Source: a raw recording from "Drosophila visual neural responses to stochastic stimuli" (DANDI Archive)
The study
The authors image neurons of the motion-detection circuit in the optic lobe of living fruit flies during visual stimulation, and alter ion channel expression in single cell types to ask how input timing relates to the speed tuning of motion detection. The direction-selective T4 (light edges) and T5 (dark edges) cells compare signals from neighbouring points; T4 receives excitation from Mi1 and Tm3 and inhibition from Mi4 and CT1.

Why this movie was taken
It is one of many recordings made to measure the responses of individual cell types; nobody chose it for what it shows. This is a female control fly with no manipulation listed (Mi1_GC6f). Mi1 neurons carry GCaMP6f (brighter when calcium rises), imaged by two-photon at 930 nm. One grey fluorescence panel; scale not recorded. The excerpt is raw frames 6409-7188 of 11368, 4 averaged per frame, giving 195 frames over 0-59.69 s (about 0.31 s each, assuming 13 Hz; the series header says 3 Hz, taken to be an error), so faster changes are blurred. Lightly smoothed, fixed contrast, enlarged 2x. Stored frames appear already motion-corrected, so black margins and jumps may occur; bleaching is uncorrected. Stimulus content and timing in this clip are not stored; stripes or uniform flicker are probably stray stimulus light. The view may be rotated or mirrored.

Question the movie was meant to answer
Does Mi1 calcium fluorescence change over time during a visual-stimulus session in a control fly, and if so, where and how?

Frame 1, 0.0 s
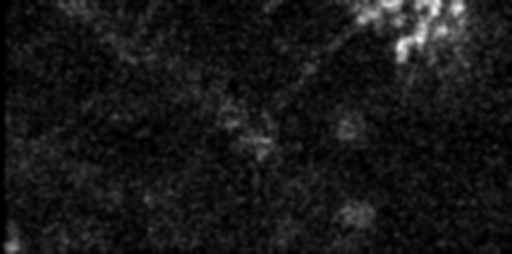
Mi1 neurons relay brightness increases through the fly's medulla, with one cell for each point of visual space. From other work, each Mi1 has a cell body in the outer cortex and one neurite that runs down its column, with arbors mainly in layers M1, M5 and M9-10. The photoreceptor target L1 releases glutamate, which inhibits Mi1. When light rises, L1 releases less, so Mi1 depolarises and calcium enters; GABAergic inhibition also helps build this ON response (PMC6845231). Its cholinergic terminals excite T4 dendrites in M10. The timing of that excitation relative to Tm3, Mi4 and CT1 input helps set T4's speed tuning, so this control fly provides the normal Mi1 calcium signal to compare with channel-altered cells.

Here GCaMP6f fluorescence is strongest in a cluster of knobbly, probably synapse-bearing arbors cut off by the field edge, including one thick, bent process. A faint, patchy band crosses the neuropil, with a still fainter line beyond it. Three tiers joined by thin parallel neurites match Mi1's three arbor layers, so the band is probably M5 and the cluster probably M9-10, the output region, although the ends could be reversed. Two dim, rounded bodies, one with a darker centre, are probably somata whose nuclei exclude the indicator. One frame cannot separate high calcium from dense expression or more membrane in focus, so whether the bright arbors are active is still open.

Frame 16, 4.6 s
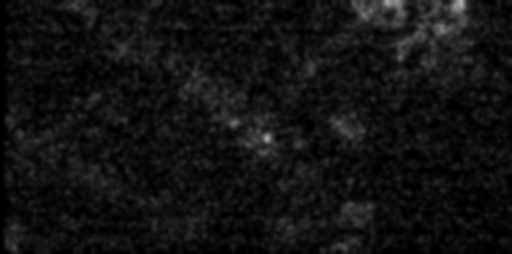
The Mi1 arbors are probably active, with calcium rising and falling in them within about a second. The bent process and the arbors nearest the band start bright and fade by 1.5 s, while the far-side swellings peak on their own at about 1.2 s. All groups then rise sharply between 3.1 and 3.7 s, and by 4.6 s the cluster has fallen to less than half of its peak. The bent process keeps its position and many neighbouring swellings brighten with it, so this looks like calcium entering a set of arbors together, probably as a light increase relieves L1 inhibition. GCaMP6f decays fast enough to allow the drop.

At the peak, a thin neurite running from the cluster toward the band also becomes clearer. The nearer putative soma and the band change little, which argues against a uniform shift in focus, although slight tissue tilt could contribute. The background, probably stray stimulus light, rises slightly at 3.1-3.4 s. That is far too weak to make the arbors brighten by itself, but coming just before their peak it would suit a real light increase. Fly somata often show weaker calcium signals than arbors. Without stimulus timing, I cannot say for certain that light drove these changes.

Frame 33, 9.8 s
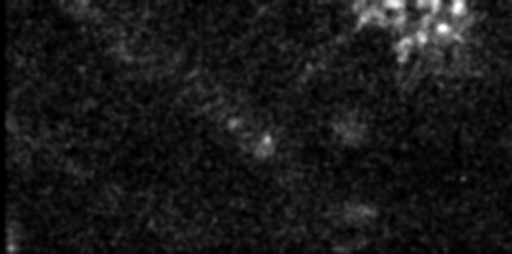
The Mi1 arbors now show calcium rising in different parts of the cluster at different times, so they probably belong to at least two cells driven separately. After the earlier peak the cluster stays low, apart from a slight rise near 7 s. The arbors on the side nearest the band then brighten, strongly by 8.3 s, when the thin neurite joining them also lights up, while the bent process stays dim. By 9.8 s the bent process and the far-side swellings are bright, while the neurite has faded.

Each Mi1 serves one column, so a light change reaching neighbouring points of visual space in turn could produce this order; spontaneous activity could too. The bent process blurs at 5.5-6.5 s, when a nearby spot appears, so a small focus shift may exaggerate its dim phase. A pure shift poorly explains the staggered rises, because the nearer putative soma and the band's two bright swellings change little. Those steady swellings may reflect mostly resting indicator rather than activity.

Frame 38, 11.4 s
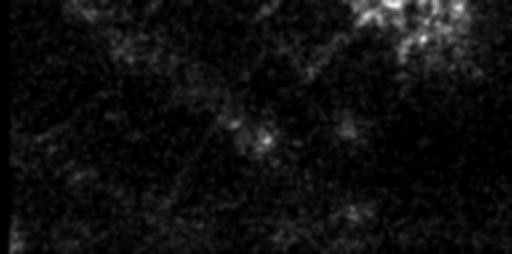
The Mi1 arbors reach a shared calcium peak at 10.2 s, then ease down over the next second. Between 9.8 and 10.2 s the side nearest the band brightens again while the bent process is also high, so groups that rose at different times now overlap. The thin neurite brightens with the near arbors and is still clear at 11.1 s, so its fading at 9.8 s was only a brief dip. This second shared rise supports the neurite belonging to one of those cells, perhaps its axon between layers. The band it points toward barely changes.

The far-side swellings lose the most, nearly half their signal by 11.4 s, while the bent process loses about a third, leaving one spot on it bright; the near arbors hold best. Calcium entry has probably weakened, as when L1 inhibition returns, and pumps are clearing what remains. The background also darkens at 11.4 s. If this is stray stimulus light, the drop would fit a dimmer stimulus. Both putative somata are slightly brighter near the peak, so a focus change may add a little. The faint line visible beyond the band at 11.4 s is probably a neurite, made clearer by the lower background or a focus shift.

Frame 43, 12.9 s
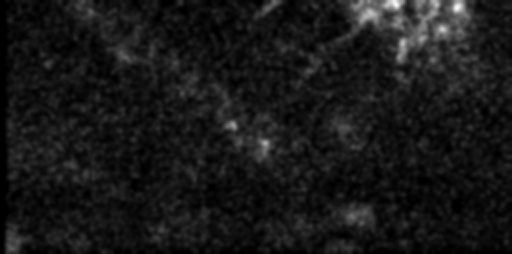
The Mi1 cell nearest the band keeps its calcium high while its neighbours decline. Its arbors stay about as bright from 11.7 to 12.6 s as just after the 10.2 s peak, and the thin neurite stays clear with them, so this cell is probably still receiving drive or clearing calcium slowly. A neurite fragment beyond the thin neurite also brightens over this period and may belong to another active Mi1.

The far-side swellings rebound briefly at 11.7 s, when the background recovers, then fall by about a third by 12.6 s. The bent process stays at a moderate level and its bright spot is gone by 12.0 s. Because the background has recovered by then, this supports a real calcium fall rather than only less stray light.

At 12.9 s the near arbors dip while the bent process and far-side swellings regain a little signal. The band's swellings sharpen too, so a small focus shift probably contributes, although a modest calcium rise on the far side fits as well. The faint neurites beyond the band come and go from frame to frame, as thin processes crossing the focal plane would.

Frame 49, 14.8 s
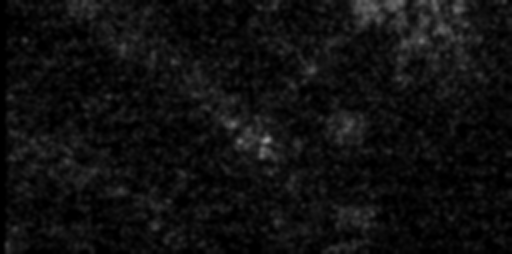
The Mi1 arbors lose calcium in stages, reaching one of their dimmest states so far by 14.8 s. The cluster and thin neurite stay fairly bright through 13.2 s, and much of the cluster keeps a moderate signal through 13.8 s.

The bent process weakens by 14.2 s, while the arbors nearest the band stay fairly bright and then drop sharply by 14.5 s. This side also held its calcium longest after the previous episode, which supports separately driven cells or slower calcium clearance there. Returning L1 inhibition could end calcium entry, leaving pumps to lower what remains.

The band's swellings and the putative soma nearer the cluster remain visible at 14.8 s, so general dimming poorly explains the cluster's loss. Softer arbor detail and the neurite's reduction to a spot suggest that a small focus shift exaggerates the final drop.

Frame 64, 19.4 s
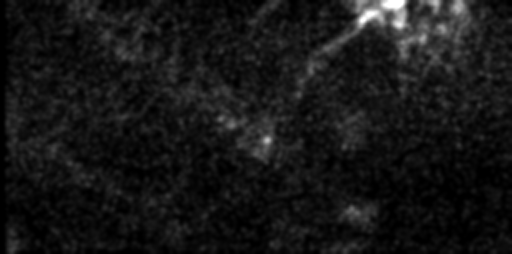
One Mi1 cell now probably leads with a strong calcium rise. By 19.4 s the arbors nearest the band have roughly doubled and far outshine the bent process, and the thin neurite lights up as a continuous process running from them and turning toward the band. Arbor and neurite rising together again makes it more likely that they are one cell, with calcium entering or spreading along its neurite as the depolarisation travels. The far-side swellings start to brighten too, but less.

Before this, weaker rises spread across the cluster, including the bent process, at about 16.6 and 17.2-17.5 s, with a dip between them, and eased by 17.8 s. The neurite is already faintly visible at 18.5 s, so focus alone poorly explains its later brightness. The nearer putative soma barely changes and the band's swellings rise only slightly, which also argues against a general change.

The contrast between weak shared rises and a strong local one fits separately driven columns, perhaps one receiving a larger light increase. The neurite fades before the band, probably leaving the focal plane, so its target stays unknown.

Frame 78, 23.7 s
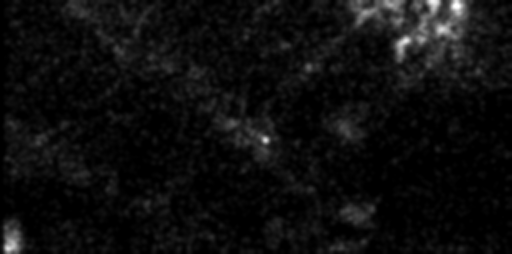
Calcium activity passes from the Mi1 cell nearest the band to its neighbours. That cell's arbors peak at 19.7 s, with a short rise in the far-side swellings, and are still bright at 20.0 s. By 20.9 s the bent process has risen as well, and by 21.5 s it and the far-side swellings are bright while the near arbors and thin neurite have faded. The near side also led the bent process at 7.4-9.8 s, so the repeated order fits neighbouring columns driven in turn, perhaps by a moving or changing light pattern, though two instances could be chance. The bent process looks blurred until 20.0 s, so refocusing probably exaggerates its rise.

The cluster dims by 22.2 s and recovers by 23.1 s, when near arbors and neurite are bright together again, further supporting one cell. By 23.7 s they weaken while the far-side swellings become brightest.

A body at the opposite corner of the view brightens several-fold from 19.7 s and stays bright. It does so without moving sideways, while the putative soma nearer the cluster stays steady, so a calcium rise in a cell body and a movement into focus are both possible.

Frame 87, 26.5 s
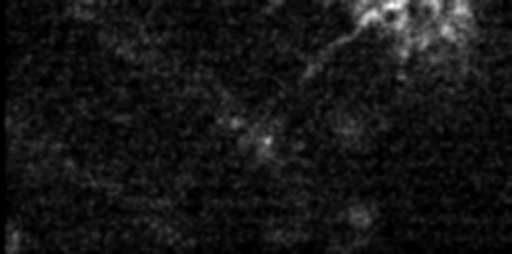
The Mi1 cell nearest the band starts a new calcium rise after the whole cluster has gone quiet. The bent process is still moderately bright at 24.0 s, but by 24.6 s nearly all the arbors have dimmed. The background is higher then, so less stray light cannot explain the loss; calcium clearance after excitation ends probably does, with some blur adding to it. The cluster partly recovers by 25.2-25.5 s, including the bent process.

By 26.5 s the near arbors and thin neurite are bright and the far-side swellings have risen too, while the bent process stays weak. The repeated pairing of near arbors and neurite strengthens the case for one cell, separately driven from the bent process. The neurite is already continuous at 25.8 s, before those arbors peak, and the bent process loses its outline by 26.5 s, so a focus shift probably contributes to the contrast.

The band's swellings remain visible with little change. The corner body fades in place over about one and a half seconds, as slow calcium clearance in a soma or a gradual loss of focus would produce.

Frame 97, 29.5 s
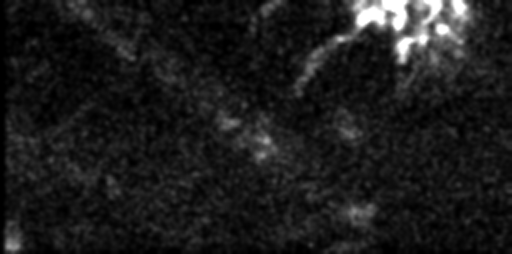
Calcium surges through the whole Mi1 cluster at once, the strongest shared rise so far. Before it, activity stays modest: the near arbors and thin neurite peak at 26.8 s and then weaken, the bent process regains its outline, and by 28.9 s the arbors are fairly dim. The rise starts at 29.2 s, and by 29.5 s the near arbors, thin neurite, bent process and far-side swellings are all very bright, so calcium built up within about 0.6 s.

The bent process has nearly the same shape at 28.6 s but is far dimmer, and the nearer putative soma does not change, so refocusing poorly explains the surge. The background, probably stray stimulus light, steps up at the same time, which would fit a light increase covering several columns and relieving L1 inhibition of these cells together; shared spontaneous drive is possible. Separate cells remain plausible, but they are not always driven in turn.

The putative soma farther from the cluster brightens by roughly 40% with the surge, so calcium may reach at least one cell body. The corner body and the neurite fragment beyond the thin neurite also brighten. The band's swellings gain only a little.

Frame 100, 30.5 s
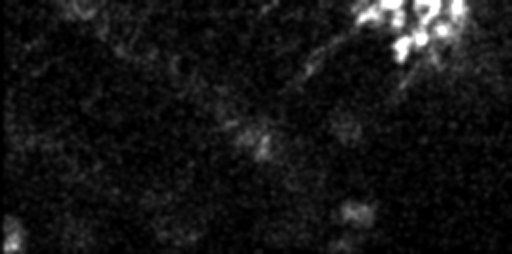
The shared Mi1 calcium surge starts to break up, with the cell nearest the band losing signal before its neighbour. The near arbors are highest at 29.5-29.8 s and have lost about a quarter of that by 30.5 s, when the thin neurite is also much weaker. The bent process and the swellings beside it are then at their brightest. Even after a rise together, these arbors fall separately, which supports different cells with their own drive or clearance. The order is not fixed, since the near side faded last at about 11-14 s.

The bent process softens at 29.8 s and sharpens afterwards, so focus shifts probably exaggerate its late brightness. A darker background at 30.5 s may make the thin neurite look weaker. The short neurite below the bent process is brighter than before the surge and clearest at 30.2-30.5 s, when the bent process is high too, so the two may be one cell.

At 30.2 s the thin neurite can be followed almost to the band's bright swellings, so it may well run to that layer, although the swellings are only slightly brighter. The putative soma farther from the cluster stays raised through 30.5 s, which strengthens the case for somatic calcium. The corner body stays bright, leaving its cause open.

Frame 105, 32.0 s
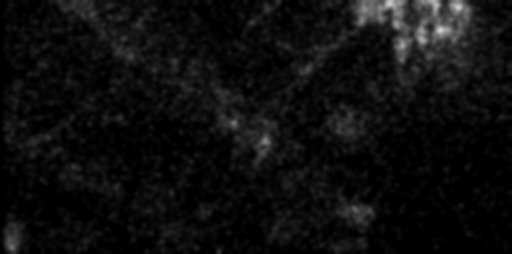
The Mi1 cluster dips, surges again and then ends its shared calcium episode, after about two and a half seconds. All groups lose roughly a third of their signal at 30.8 s and regain most of it by 31.1 s. The arbors keep almost the same outline through the dip, and the background had darkened one frame earlier, so a brief fall in light drive is a fair explanation; the band's swellings weaken too, so focus may add to it. At 31.1 s the far-side swellings are brightest, while the near arbors return only to their 30.5 s level, which keeps the two sides distinct.

The near arbors and bent process fall by 31.7 s, the far-side swellings mainly by 32.0 s. Returning L1 inhibition could stop calcium entry and let pumps clear it. The nearer putative soma and the band's swellings remain visible, so general dimming poorly explains the loss, though a darker background and softer bent process at 32.0 s probably exaggerate it.

At 31.7-32.0 s the thin neurite can again be traced almost to the band while its arbors dim, which strengthens that route and suggests its distant part entered focus or clears calcium more slowly. The farther putative soma and the corner body fade with the cluster, making calcium somewhat more plausible for both.

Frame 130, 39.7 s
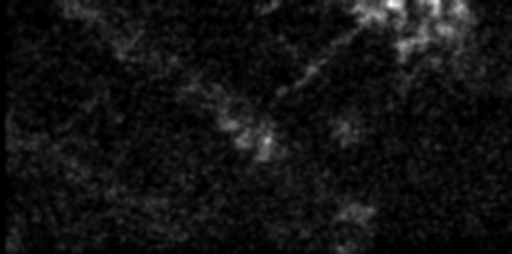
The far side of the Mi1 cluster fires once more on its own before a long quiet spell. At 32.9-33.8 s the bent process and far-side swellings rise again by about half, while the near arbors barely brighten and the thin neurite stays faint for much of it. Neighbouring cells must therefore be able to rise without the near one, as separately driven columns would. This activity fades from 34.2 s.

From about 34.5 s the cluster is quiet, with its lowest levels near 35.1 and 38.2 s, so calcium entry is probably weak while L1 inhibition persists. The bent process also blurs from 37.2 s, so part of that loss is probably focus.

At 38.5-39.7 s the near arbors recover modestly and the thin neurite becomes continuous, reaching almost to the band by 39.7 s, which further supports that route and the pairing with those arbors. I would call this a modest local calcium rise: the band's swellings sharpen from 39.4 s and the bent process shows a more sideways outline, so a focus shift contributes. Stray light does not rise then, so it cannot explain the recovery.

The corner body is nearly gone from 34.5 s, as low calcium or loss of focus would produce.

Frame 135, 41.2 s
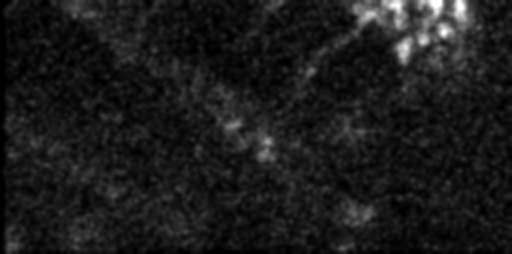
Calcium surges through the whole Mi1 cluster again, ending the quiet spell with another strong shared rise like those at 3.7, 10.2 and 29.5 s. The modest recovery does not build steadily into it: the near arbors stay low and the neurite weakens after 40.0 s, and the cluster is still dim at 40.9 s. By 41.2 s the near arbors, bent process and far-side swellings are all very bright, so most of the increase comes within about 0.3 s. The background, probably stray stimulus light, is at its darkest at 40.0-40.3 s and steps up at 41.2 s. A light increase relieving L1 inhibition in several columns at once would fit this, though shared spontaneous drive remains possible.

The bent process has a similar compact shape at 40.6 s but is far dimmer, while the band's swellings stay about the same and the putative soma nearer the cluster weakens slightly. The background gain is also much smaller than the arbor gain. Neither refocusing nor stray light alone therefore explains the surge, although sharper focus probably adds to it.

The thin neurite is only slightly brighter at this point. The corner body stays faint, unlike during the 29.5 s surge, so it does not simply share the cluster's calcium activity.

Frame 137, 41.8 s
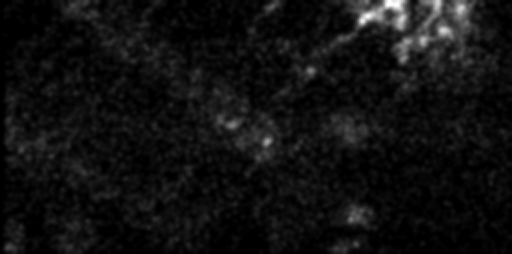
The shared Mi1 calcium surge peaks at about 41.5 s and then falls quickly in every group. The near arbors, bent process, far-side swellings and thin neurite all gain signal from 41.2 to 41.5 s, the neurite most sharply, so calcium is still building. By 41.8 s each arbor group has lost about a third, with the near arbors losing slightly less. That difference is too small to show slower clearance there. The background, probably stray stimulus light, darkens at 41.8 s, so a fall in light that restores L1 inhibition could explain such a prompt shared drop.

The bent process changes from a compact shape to a knobbly, branched one, and a fine connecting process appears beside it, so a focus shift probably adds to its loss.

The neurite fragment beyond the thin neurite brightens at 41.5 s and remains visible, as it did in the 29.5 s surge. It may belong to another Mi1 cell driven at the same time. A second short neurite below the bent process brightens at 41.5 s and fades with it. One of the band's swellings is briefly brighter at 41.5 s, the weak sort of rise expected if that layer takes part.

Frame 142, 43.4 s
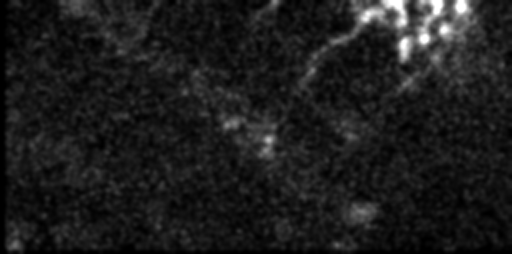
The Mi1 arbors drop out of the shared surge, then fire a second one about two seconds after it began. By 42.2 s the whole cluster is dimmer. Calcium then stays modest through 43.1 s, as clearance with some loss of focus would produce. At 43.4 s the near arbors, bent process and far-side swellings are all very bright, so most of the rise took about 0.3 s. The bent process is already compact at 43.1 s, so refocusing cannot explain the surge alone, though sharper band swellings suggest a small contribution. The background, probably stray stimulus light, begins to rise at 43.1 s and is high at 43.4 s. Repeated light increases across several columns could therefore drive this, as could shared spontaneous input.

The thin neurite brightens with the near arbors. The second neurite below the cluster, roughly parallel to it, reappears and nearly doubles in brightness with the bent process, as it did at 41.5 s. This may be a neighbouring Mi1's axon filling with calcium, which would place the two sides of the cluster in different columns. The putative soma farther from the cluster also starts to brighten.

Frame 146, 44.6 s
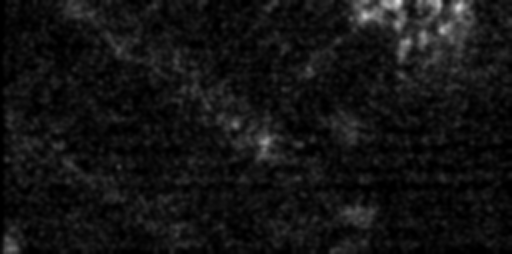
The second Mi1 surge ends after about a second, as calcium entry probably stops and pumps clear what remains. The bent process and near arbors are very bright at 43.7 s and weaken slightly to 44.3 s. The whole cluster then drops by 44.6 s. Returning L1 inhibition could cause this, as could the end of a spontaneous input; the background also falls from its 44.0 s high before the drop. The bent process keeps nearly the same outline from 44.3 to 44.6 s and the band's main swelling stays bright, so blur poorly explains the final loss.

The putative soma farther from the cluster is brightest at 43.7 s and fades over the next second with the arbors, while the nearer one stays steady, so the farther body again behaves like a soma with a modest calcium signal.

The thin neurite extends almost to the band at 43.7 s, then fades with the near arbors to little more than a spot, again supporting one cell. The second neurite weakens by 44.0 s, sooner than the bent process, so focus affects its visibility. Having brightened with the bent process in several surges, it probably carries calcium as well.

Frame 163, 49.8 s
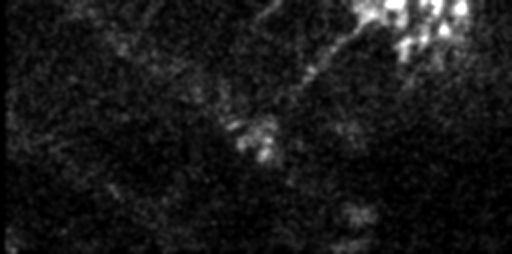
Calcium surges through the whole Mi1 cluster again after about four quiet seconds, and this time the middle band may take part. The arbors are dimmest around 46.2-46.5 s, when the bent process is smeared into a straight streak, so motion or focus exaggerates that low. The near arbors partly recover by 47.4 s, with a brief weak rise across the cluster at 48.0 s. At 48.9 s the thin neurite is already continuous almost to the band while the bent process stays dim. The arbors rise from 49.5 s, and by 49.8 s near arbors, bent process and far-side swellings are all very bright, as a light increase relieving L1 inhibition across columns could produce.

The band's main swellings nearly double and grow into a brighter group just where the neurite points. If the band is M5, these would be the middle arbors of the same Mi1 cells filling with calcium; in another fly M5 is one of the layers where Mi1 calcium signals are recorded (PMC6845231). A focus shift could reveal them too; the nearer putative soma changes only slightly. The neurite fragment beyond brightens again, as in earlier shared surges. The corner body is visible at 44.6 s but faint now, so it does not share this surge.

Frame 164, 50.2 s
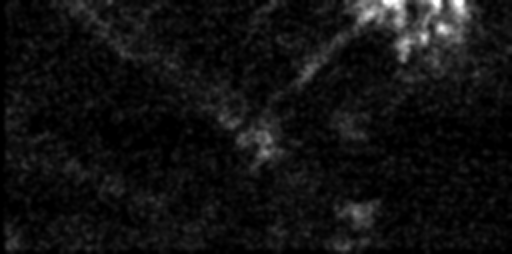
The Mi1 surge is already past its peak within one frame, although the cells still hold raised calcium. The bent process, the round swelling beside it and the near arbors all weaken by 50.2 s but stay well above their quiet level. Calcium entry may be slowing as L1 inhibition returns, and GCaMP6f can decay this fast. The arbors also lose sharp edges, so a focus shift probably causes part of the loss. The putative soma farther from the cluster is slightly brighter, which argues against general dimming and would fit a slower calcium signal in a cell body.

The thin neurite stays continuous almost to the band, broader and softer, while the fragment beyond it weakens strongly. The band's swellings shrink and dim along with the arbors. That would fit middle-layer arbors sharing the Mi1 calcium signal, but blur would produce the same change, so this one step does not settle whether the band took part in the surge.

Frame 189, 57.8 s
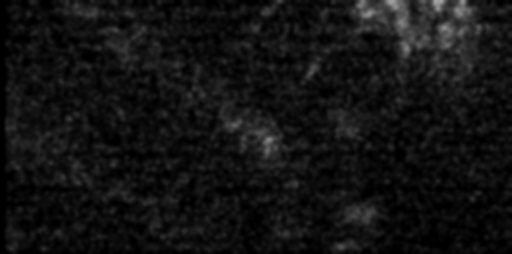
The Mi1 cluster stays active for about four seconds after its latest surge, with several smaller rises, and only then settles into a low-calcium state. The far-side swellings and bent process recover at 50.8-51.4 s. A further surge is led by the cell nearest the band: at 53.2 s its arbors brighten by more than half in one frame, and the thin neurite nearly doubles and shows as a continuous process, while the bent process and far-side swellings rise much less. The neurite fragment beyond brightens as well. The background, probably stray stimulus light, steps up at 52.9 s, just before, so a light increase favouring that column is plausible.

The cluster falls from 53.8 s and is dim by 54.8 s, as returning L1 inhibition or loss of spontaneous input lets pumps clear the calcium. The bent process keeps its outline through 54.2 s, so the early decline is probably real; its softer form afterwards means focus exaggerates the low. A weak rise in the near arbors and thin neurite at 56.9-57.2 s fades again by 57.8 s.

The thin neurite shrinks to a fragment at 51.4 s while its near arbors stay bright, so focus controls part of its visibility. The band's main swelling remains visible after the arbors dim, as resting indicator would.

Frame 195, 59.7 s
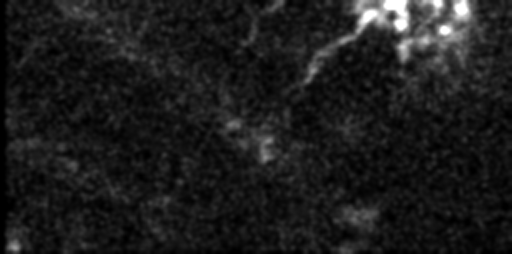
Calcium rises first in the Mi1 cell nearest the band, then across the whole cluster as the clip ends. The near arbors and thin neurite brighten from 58.2 s and are strong by 58.5 s while the bent process stays dim, again supporting one separately driven cell. They weaken by 59.1 s, partly recover at 59.4 s, and by 59.7 s bent process and far-side swellings surge with them. The background also steps up at 59.4-59.7 s. A local light increase followed by a wider one could relieve L1 inhibition in this order, as could spontaneous drive.

The bent process has a similar shape at 59.1 s but is much dimmer, and the putative soma nearer the cluster does not brighten, so neither focus nor stray light alone explains the surge. The band's swellings and the farther putative soma gain only a little. The neurite fragment beyond reappears, as in earlier shared surges, and the corner body returns too.

Over the minute, Mi1 calcium clearly changes in these arbors and neurites, sometimes locally and sometimes together. The band brightens weakly with them, as does the farther putative soma, while the nearer one shows no response. The faint background, probably stray stimulus light, tends to rise about 0.3 s before the arbors do, which favours a light-driven response. Proof still needs the stimulus record.

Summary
Mi1 neurons carry brightness increases through the fly's medulla. In other work, light reduces L1's glutamate release, which relieves inhibition of Mi1, with GABAergic inhibition also contributing (PMC6845231). Calcium then enters and Mi1's cholinergic terminals excite T4; calcium falls when inhibition returns. Here GCaMP6f reports repeated calcium rises in a cluster of Mi1 arbors, probably M9-10 and probably from several cells. The whole cluster surges at about 3.7, 10.2, 29.5-31.4, 41.2-41.5, 43.4-44.3 and 49.8 s, and again, less evenly, at 59.7 s. Most of these rises take under a second, and the falls take from under a second to a few seconds. Quiet spells lie between them, the longest at about 34.5-41 s. At other times the rises are local: the arbors nearest the middle band lead at 8.3, 19.4, 26.8, 53.2 and 58.5 s, while the bent process and far-side swellings rise largely alone at 32.9-33.8 s. The thin neurite follows the near arbors, and a second, parallel neurite follows the bent process. The middle band, probably M5, and one putative soma brighten weakly during surges. Focus shifts exaggerate some rises and falls.

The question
Mi1 calcium fluorescence does change over time, most strongly in the arbor cluster and the neurites leaving it. The arbors are dim at 14.8 s but very bright at 30.5 and 43.4 s, while the putative soma nearer the cluster stays steady, so general dimming or stray light poorly explains the difference. The changes are episodic, sometimes local (19.4, 33 s) and sometimes shared (29.5, 41.2 s). During surges the cluster more than doubles, the band's swellings gain roughly 15-20%, and the farther putative soma gains about 40%. The movie answers whether and where clearly, but how only partly: focus shifts, frame averaging and missing stimulus times prevent measurement of true kinetics. A faint background that tends to rise just before the arbors favours light as the driver without proving it.

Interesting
First, near arbors rise before the bent process at 7.4-9.8, 19.4-21.5 and 58.2-59.7 s, yet the far side can rise without them (33 s) and the whole cluster also surges together. Each side has its own parallel neurite, as two columns would. Neighbouring columns may receive local or wide-field drive. I am fairly confident of the two groups, less of any fixed order. Single-cell labelling with mapped receptive fields and stimulus timing would test it.

Second, the band and farther putative soma respond far less than the cluster. In another control recording the corresponding middle layer rises about threefold with its arbors, so the weak response here may reflect less active columns or poor focus. Confidence is moderate for the weak rises and low for their cause. Volumetric imaging with a calcium-independent marker would show whether the parts connect and respond together.

Third, the background, probably stray stimulus light, leads the arbors by about 0.3 s, for example at 3.1-3.7, 41.2-41.5 and 52.9-53.2 s, and it darkens just before or during several falls. This is what an ON cell driven by brightness would show. Confidence is moderate, because the background is not a stimulus record. Aligning the recording to stimulus times, with faster imaging, would test it.

